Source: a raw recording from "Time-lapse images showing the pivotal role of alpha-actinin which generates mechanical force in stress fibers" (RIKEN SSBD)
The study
The authors reduce the actin crosslinker alpha-actinin in mouse C2C12 myoblasts with an shRNA against all four isoforms, and compare these cells with cells expressing a non-targeting shRNA. The collection holds confocal time-lapse of stress fibers, FRAP of GFP-actin, and 4-hour phase-contrast migration movies on fibronectin-coated glass or soft (2.3 kPa) polyacrylamide gel.

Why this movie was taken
It is one of several single-cell migration recordings, made to compare knockdown and control cells on the two substrates. This one shows knockdown cells, seeded sparsely on fibronectin-coated glass and grown overnight. Grey is phase contrast (37 C, 5% CO2); there is no fluorescence, so alpha-actinin and stress fibers are not labelled. 25 frames, 10 min apart, 0 to 240 min; 0.441 µm per pixel, field 353 x 265 µm. No stimulus or drug is recorded. One of 7 focal planes (2 µm apart) is shown throughout. Contrast is fixed, so bright halos can clip; drift and background are uncorrected. Whole-field brightness changes are probably instrumental, and stationary blurred rings or shading are probably out-of-focus material or optics (both inferred).

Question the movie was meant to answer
How do alpha-actinin knockdown cells on glass move and change shape, if at all, over 4 h?

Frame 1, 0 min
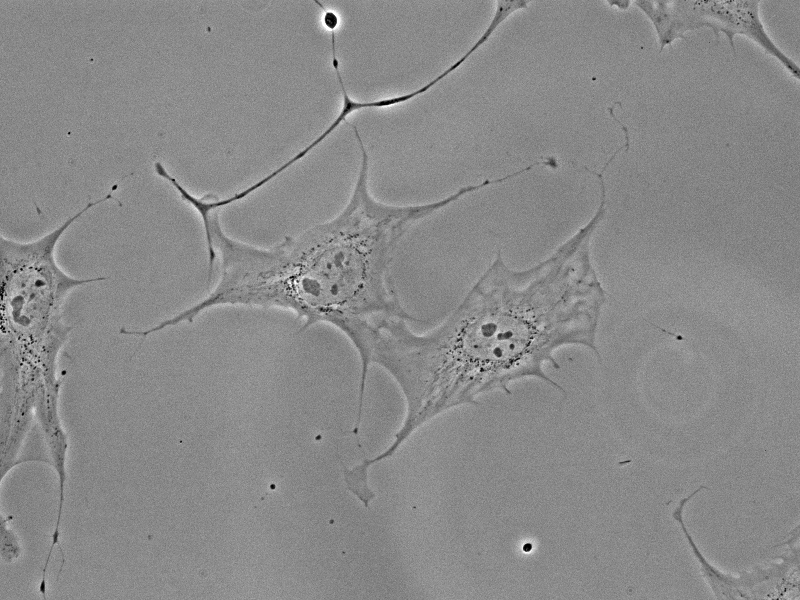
These are C2C12 myoblasts, muscle precursors that crawl by pushing out actin-rich protrusions, gripping fibronectin through integrin adhesions, pulling with myosin II and releasing the rear. In adherent cells generally, alpha-actinin crosslinks actin filaments in stress fibers and helps couple them to adhesions. Depleting it could therefore alter how force is built up, passed to the glass and used to move the cell body. This movie probes that through shape and movement alone, since neither alpha-actinin nor stress fibers are labelled.

At the start the myoblasts are attached and thinly spread. The two central cells have flat, low-contrast cytoplasm, intact nuclei with dark nucleoli, and granules, probably vesicles or lipid droplets, gathered around the nucleus. They touch or overlap where their margins meet. Their edges curve inward between pointed extensions, as expected when membrane and cortical tension pulls against a few anchored sites, so the cells evidently still hold tension. Several extensions taper into long, beaded threads, probably tails or retraction fibers that have not let go. The lower central cell has a broader, ruffled side opposite a narrow tail with a flared tip, hinting at polarity, but one frame cannot show direction. Above them, a thin, dense branched process probably belongs to another, strongly elongated cell.

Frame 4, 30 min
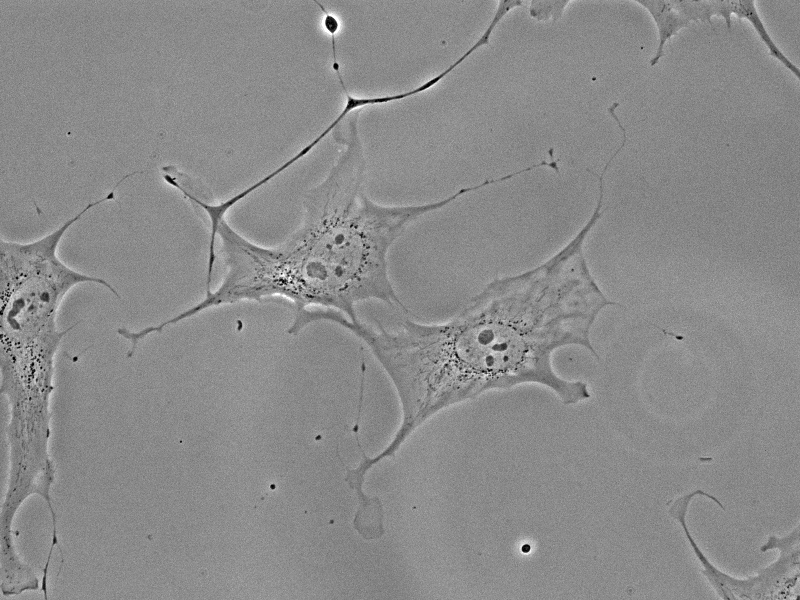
The myoblasts are actively remodelling their edges, and protrusion is outpacing movement of the cell bodies. The upper central cell pushes a thin sheet toward the branched process; it is broad by 20 min and reaches the process by 30 min, probably driven by branched-actin assembly. Its nucleus shifts about 8 µm the same way, while the opposite margin draws in and leaves a tail as a thin thread on the glass. This fits contraction pulling the body off a rear anchor that held.

The lower central cell's nucleus barely moves. Its flared tail tip advances roughly 14 µm as a rounded lamella and its flank grows a new blunt arm, so that tail is not simply a trailing rear, as I suggested earlier. At the left, the neighbouring cell fills the cleft between its two legs and spreads a broad foot.

Depleted cells can therefore still protrude and retract, but competing protrusions may limit net travel. Any defect needs the control for comparison.

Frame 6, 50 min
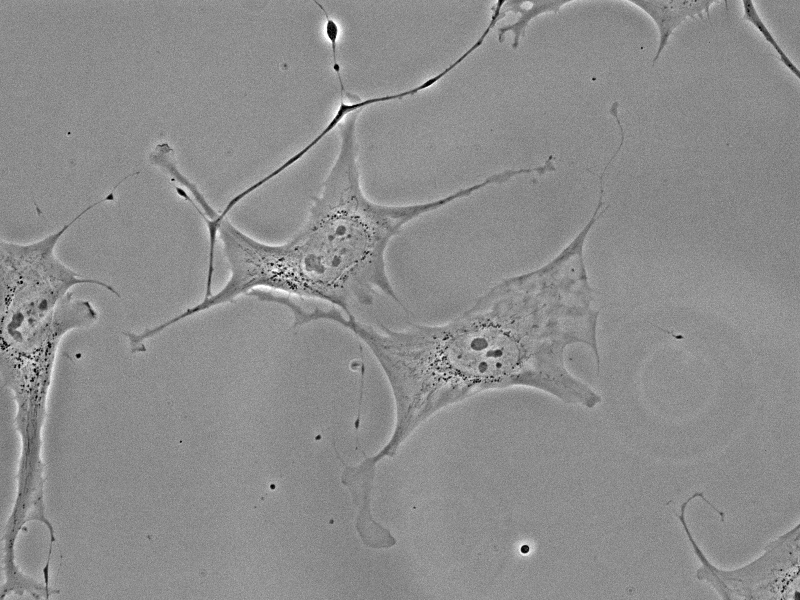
Protrusion is now switching on and off at separate sites, while the cell bodies stay nearly in place. The left cell shows this most sharply: its flank beside the nucleus carries only a small spiked bump at 40 min, yet by 50 min it has pushed out a blunt, ruffle-tipped lobe about 15 µm long. Rac- and Arp2/3-driven actin assembly is the likely engine, as in other crawling cells. Below the nucleus its trunk narrows from roughly 18 to 10 µm, probably by contraction or redistribution of cytoplasm.

The upper central cell's forward sheet narrows to a concave-sided spike, so that advance has partly collapsed. Its long beaded arm thickens almost to the tip, so I was too quick to group such threads with tails and retraction fibers.

The lower central cell's tail lamella and flank arm each lengthen by about 6–7 µm, while its nucleus shifts only about 4–5 µm. Opposing anchors probably cancel much of the pull, though without the control this cannot be attributed to alpha-actinin loss.

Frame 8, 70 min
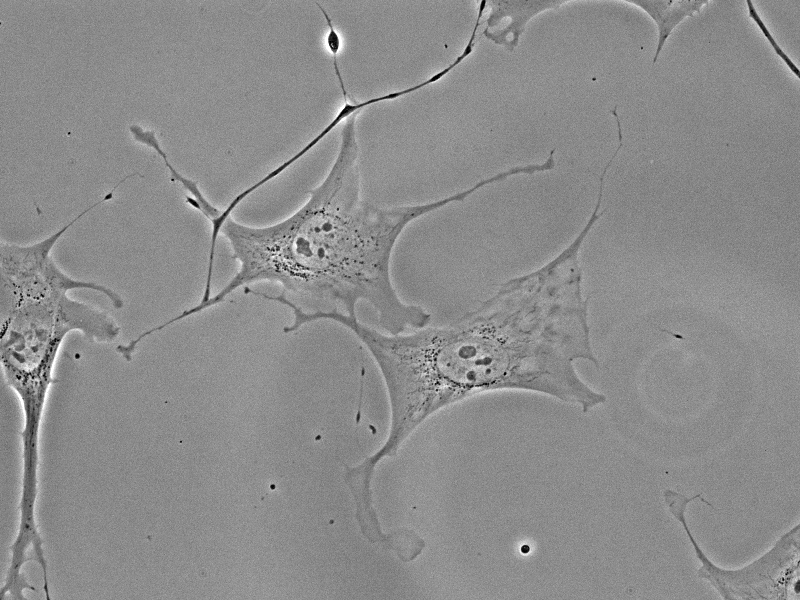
The myoblasts keep forming new protrusions, and now the nuclei are moving too, not always toward the most active edge. The left cell's new lobe advances about 13 µm and loses its ruffled tip, becoming a broad, flat lamella. This suggests the sheet is gaining adhesion, although integrins are not visible. Its nucleus instead shifts about 8 µm toward the long trunk, which thins further, so the lobe is not yet pulling the body along.

The upper central cell turns a thin spike facing its neighbour into a blunt lobe reaching the neighbour's margin, while its nucleus moves about 7 µm the other way. Actomyosin tension or cytoskeletal rearrangement around the nucleus could do this.

In the lower central cell, the flank arm nearly stalls, but the tail lamella swings sideways, adding about 13 µm, and the nucleus moves roughly 6 µm tailward, continuing its earlier slow drift that way. That makes the tail a possible new front, though still tentatively. Protrusion and nuclear movement thus appear loosely coupled here; only the control could show whether alpha-actinin loss contributes.

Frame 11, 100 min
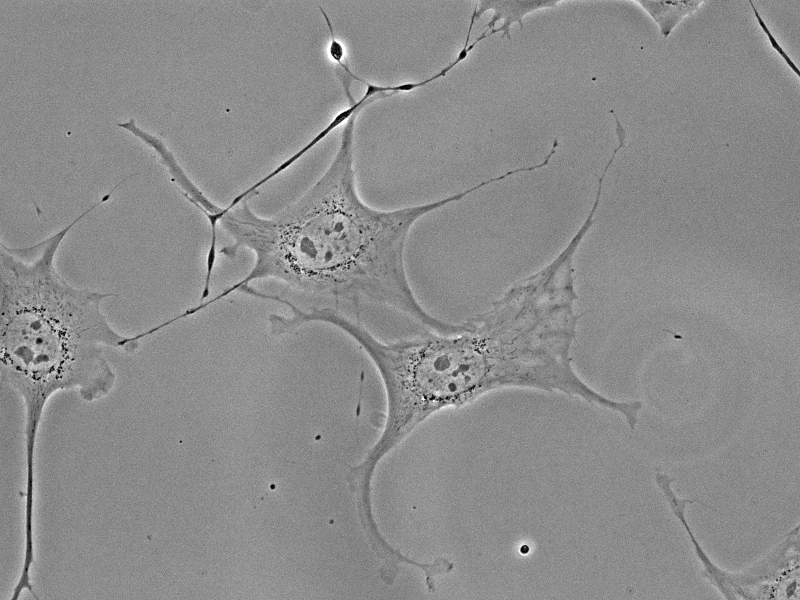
The left myoblast is now becoming polarised. By 80 min the gap between its lobe and arm has mostly filled, making one broad lamella that meets the upper cell's tail tip. The edge then ruffles beside that contact. The trunk thins to a thread and the nucleus, now ringed by granules, shifts a few micrometres toward the lamella. At 70 min the lobe was not pulling the body; traction there, with contraction emptying the trunk, may now be starting to. From 80 to 100 min its nucleoli also turn together by roughly 40°, so the nucleus is rotating inside the cell, probably under unbalanced cytoskeletal forces.

The lower central cell's nucleus moves roughly 10 µm, mostly before 90 min, still toward the tail side and away from the flank arm, then slows as the broad tail lamella collapses into a narrow, branched tip. The flank arm nevertheless lengthens by about 15 µm the other way, so body movement does not follow the arm that grows most.

The upper cell's lobe and beaded arm thin again, showing that these protrusions are reversible. Depleted cells can evidently break symmetry, but the control must show whether they do so less stably.

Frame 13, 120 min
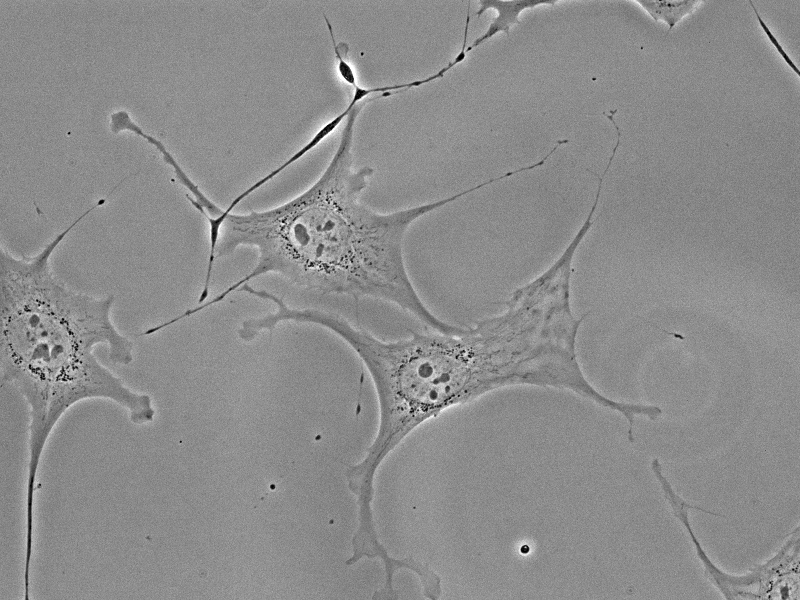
The left myoblast is splitting its front rather than settling on one, so my call that it was becoming polarised was premature. By 120 min a cleft divides the broad lamella: the lower arm has advanced about 20 µm, while the upper lobe stays short and curled. The upper cell's tail draws back about 12 µm and loses contact with it, probably as an adhesion released. The left nucleus moves only about 4 µm toward the arms, but it keeps rotating, its nucleoli turning together by a further 30° or so; motors and cytoskeletal flow drive such rotation in other cells.

The lower central cell is the one that travels. Its nucleus moves another 8–9 µm on much the same heading as before, away from its old broad side and into the corner between the tail and a second arm beneath the upper cell. That second arm extends by about 14 µm and the tail spreads new lamellae again, while the flank arm behind the nucleus lengthens by only about 7 µm. The old broad side is probably becoming the rear.

The upper cell grows a small spike into a ruffled lobe, and its perinuclear granule ring loosens, perhaps through altered transport, though focus could contribute. Protrusion remains vigorous in all three cells, but only the lower one turns it into steady travel.

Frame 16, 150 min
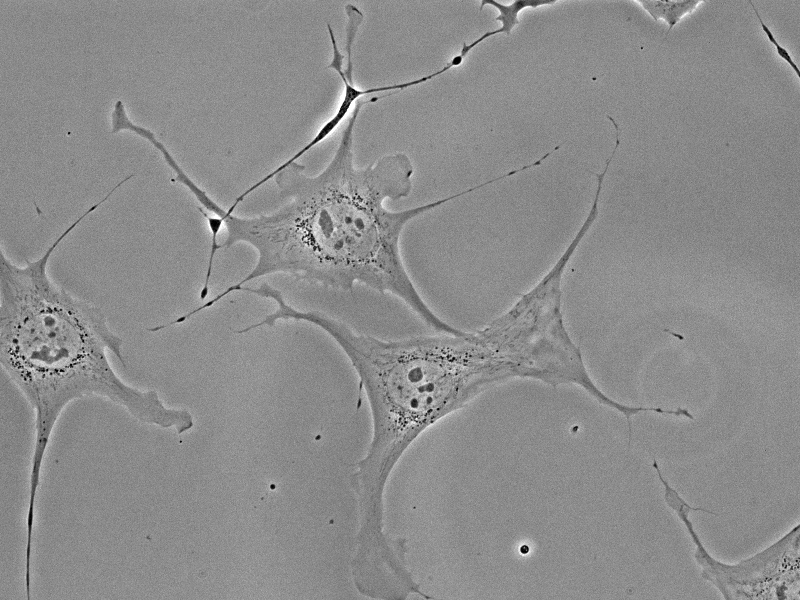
The left myoblast is resolving its split front in favour of one branch: the lower arm advances steadily by about 18 µm, while the upper lobe briefly extends, then collapses into a narrow, pointed remnant. Fronts may be competing for actin regulators or through membrane tension, which limits secondary fronts in neutrophils [PMC4900667]. Its nucleus shifts only about 3–4 µm, so traction has barely moved the body.

In the upper cell, nucleus and protrusion now agree. The ruffled lobe expands into a broad lamella and the nucleus moves about 11 µm toward that side. Its granules gather behind the nucleus, so the loosened ring was probably the start of this rearrangement.

The lower central cell keeps its heading. The nucleus moves about 7 µm more toward the tail, which fills into a broad lamella, while the blunt tips of the arm beneath the upper cell shrink to threads. By 150 min the nucleus lies about 40 µm from its start, roughly 0.27 µm/min, so persistent travel is possible even as single fronts come and go.

In the thin branched cell, a dense swelling slides along its branch and merges with the junction by 130 min, and the thickened mass then spreads onto the next branch. Moving cytoplasm or a compact cell body could do this. A pale branch then extends.

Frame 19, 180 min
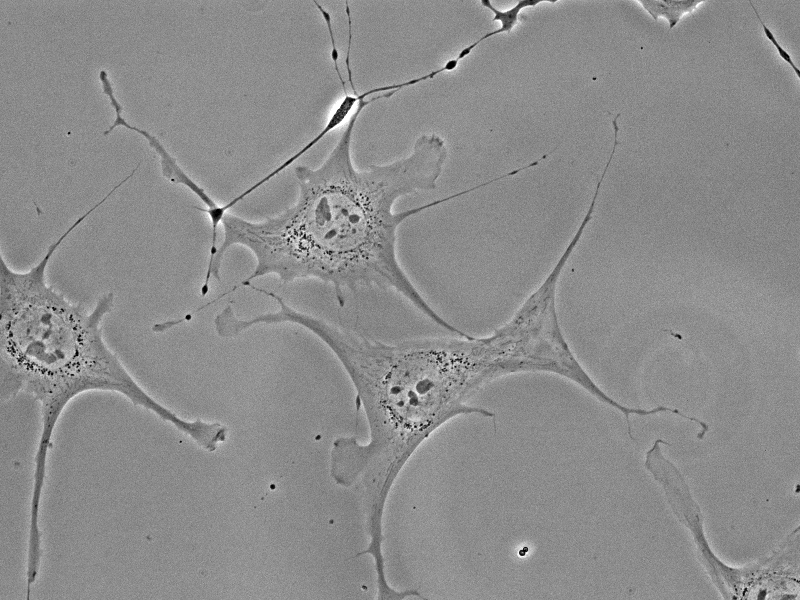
The lower central myoblast's nucleus is now spinning rather than travelling. Its nucleoli keep their arrangement while turning steadily together by about 80°, yet their centre moves only about 4 µm, half or less of its earlier pace. In other cells, microtubule motors and actin flow coupled to the nuclear envelope produce such rotation; unbalanced forces probably do so here. Meanwhile the tail lamella collapses into spikes, the arm beneath the upper cell rebuilds a paddle-like tip, and a new lobe forms on the trunk.

The upper cell's lamella collapses into ragged spikes by 160 min, and the nucleus retreats about 6 µm by 170 min. The lamella then re-extends past its former edge and the nucleus moves back about 6–7 µm on that side by 180 min, strengthening the case for intermittent coupling.

The left cell's lower arm advances about 16 µm with little nuclear movement. A swelling runs outward along its thread-like trunk at roughly 2 µm/min, leaving it thicker, probably through cytoplasmic inflow or a travelling actin-rich protrusion. I was therefore premature to treat this trunk as emptying for good.

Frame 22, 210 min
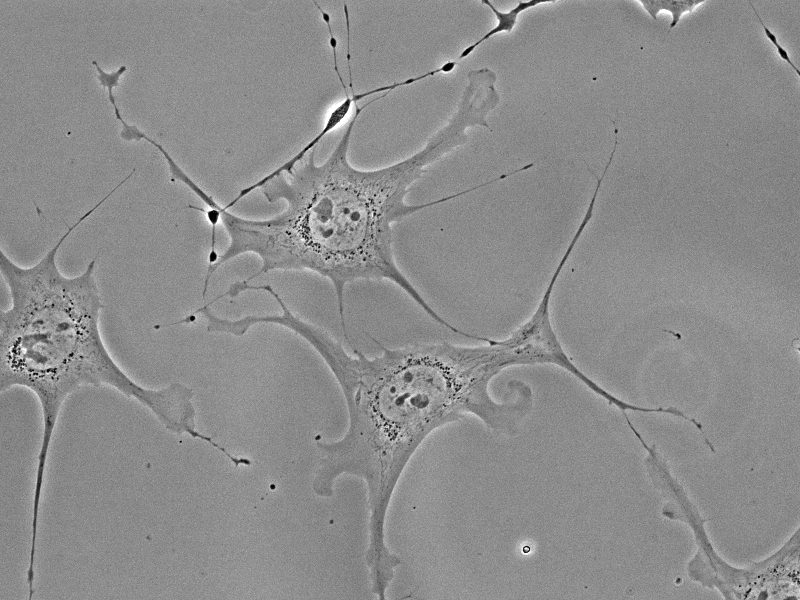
The myoblasts keep separating protrusion from travel, and two nuclei now turn almost on the spot. The lower central nucleus rotates roughly 70° more by 200 min, then stops, with almost no translation; nearby, a thin spike becomes a curled lobe. The left nucleus swings by about 50°, mostly before 190 min, opposite in sense to its turn before 120 min, so the torque on it can reverse.

The upper cell's lamella drives out about 36 µm at 1.2 µm/min, its base narrowing into an arm, yet the nucleus shifts only about 5 µm and returns. I overrated the earlier coupling: this front probably lacks the contractile pull, or rear anchors resist it. Another thin process extends about 20 µm to the lower cell's edge.

The left cell's arm tip thins to a thread while a swelling behind it moves outward about 10 µm and opens into a new lamella, favouring a travelling actin-rich protrusion over passive inflow.

A neighbour's lamella meets the lower central cell's flank arm at 200 min, then collapses to a thread as lobes form nearer its body. This resembles contact inhibition of locomotion, but lamellae here also collapse without contact.

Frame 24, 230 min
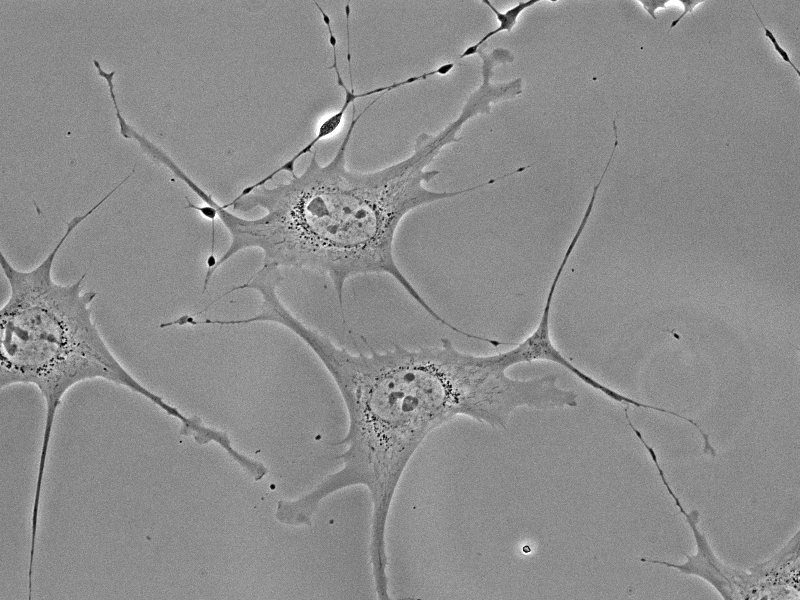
The myoblasts keep recycling their fronts, and stretching of the upper cell's nucleus shows that forces now reach its interior. That nucleus goes from nearly round (about 26 × 29 µm) to a tilted oval (about 33 × 22 µm), and its nucleoli spread apart, yet its centre barely shifts. Opposed pulling or sideways squeezing by actin cables could do this. Its long front meanwhile forks, each branch about 10 µm further out.

The lower central cell opens its curled lobe into a flat lamella reaching 20 µm further, and its trunk lobe shoots out into an arm more than 20 µm long within 10 min, while the arm beneath the upper cell collapses to threads. Its nucleus resumes turning, by about 20°, and shifts only about 2 µm.

The left cell refills the thread at its arm tip within 10 min, about 3 µm/min, suggesting that retained attachments guide re-extension. The arm then thins, and the nucleus moves about 6 µm away from it while turning a further 35° or so.

The lower-right neighbour's thread still reaches the central cell's flank arm, and its new lobe collapses to a spike without contact, weakening my contact-inhibition reading.

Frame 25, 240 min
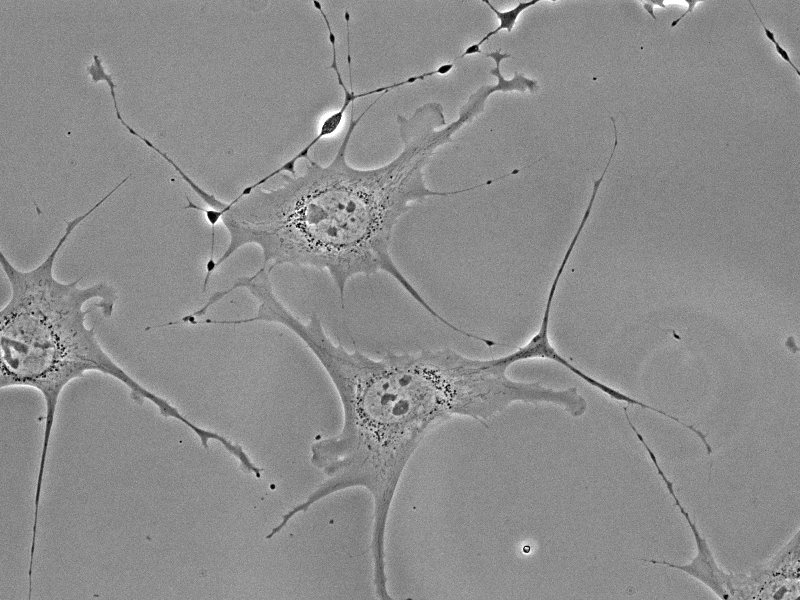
The upper cell's nucleus springs partly back, so the forces stretching it were probably transient. Its long axis shortens from about 33 to 27 µm, and its nucleoli draw closer and turn by roughly 20°, while its centre stays put. Released tension and elastic recoil would fit; a changed tilt of the nucleus could contribute.

All three main cells thin existing arms and open lobes closer to the body. A long arm that crosses the dense branched process, probably the upper cell's and now over 80 µm long, drains to a beaded thread with a small fanned tip, while a 15–20 µm lamella unfurls along the upper cell's other long front. The lower central cell's trunk arm narrows from a paddle to a spiky point as a curled lobe grows beside it, and the left cell does likewise. Limited actin or membrane may be shifting between fronts, though the lower cell's threads beneath the upper cell also refill.

Nuclei move only about 5 µm or less, so the recording ends with vigorous but poorly sustained protrusion. Only the control can show whether alpha-actinin loss causes this.

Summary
The C2C12 myoblasts crawl through a cycle of actin-driven protrusion, adhesion to fibronectin, myosin contraction and rear release, inferred here from shape alone. At 0 min they are spread and tense. From 30 to 70 min they extend competing lobes, and from 80 to 180 min lamellae spread, split and collapse, often within 10–30 min. The lower central nucleus turned through about 150° between 150 and 200 min. The left nucleus turned roughly 75° from 80 to 120 min and about 85° back from 180 to 230 min. The upper nucleus stretched and partly recoiled at 230–240 min.

The cells differ in travel. The lower central nucleus kept one general heading throughout, away from its initially broad side and toward its tail and the arm beneath the upper cell. It covered about 40 µm by 150 min (0.27 µm/min), then slowed while it rotated, ending about 50 µm from its start. The broad side, my first candidate front, narrowed by 120 min and by 210 min was a thin, branched rear. The upper and left nuclei ended only about 20–25 µm away, mostly moved by 120 and 70 min respectively.

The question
The movie answers this partly. It shows clearly that these knockdown cells can protrude, retract, change polarity and move on glass: the lower cell's displacement and repolarisation appear at 0, 120 and 210 min. Shape changes are larger than travel in the upper and left cells: the upper cell's front extends and forks by 240 min, while its nucleus shifts little after 120 min. All three end with longer, thinner arms. Stationary debris, moving under 1 µm, argues against drift. However, three main cells, one cut by the field edge, cannot give a population speed. In two control recordings on glass, lobes also extend and collapse, and four nuclei ended 7 to 84 µm from their starts, a range that includes all three cells here. Other work reports softer stress fibers after alpha-actinin depletion [PMC11347286], but without labels the movie cannot show what that loss causes.

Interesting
1. The lower nucleus rotates at roughly 3° per minute with little translation, and the left nucleus turns one way and later back. Four control nuclei never turned more than about 50° from their starting angle, too few to call a difference. This could mean unbalanced pulling by microtubule motors or actin flow. I am confident of the rotation, not the cause. Nuclear and microtubule labels, with dynein or LINC-complex disruption, would test it.

2. The lower cell's old broad side becomes a dense, branched strand that stays attached through 240 min, perhaps because its adhesions release slowly. The narrowing is clear; the cause is a guess. Labelled paxillin and traction microscopy, in knockdown and control cells, would test it.

3. Thin processes become beaded, strikingly in the upper branched process by 210–240 min, where a dense swelling had merged with the junction by 130 min. Another swelling travelled along the left trunk at about 2 µm/min around 160–180 min. Beads could reflect membrane tension exceeding cytoskeletal support, and the travelling swelling an actin wave. I am fairly sure of the shapes, unsure of mechanisms. Actin and membrane labels, tension probes and Arp2/3 inhibition would help separate these.

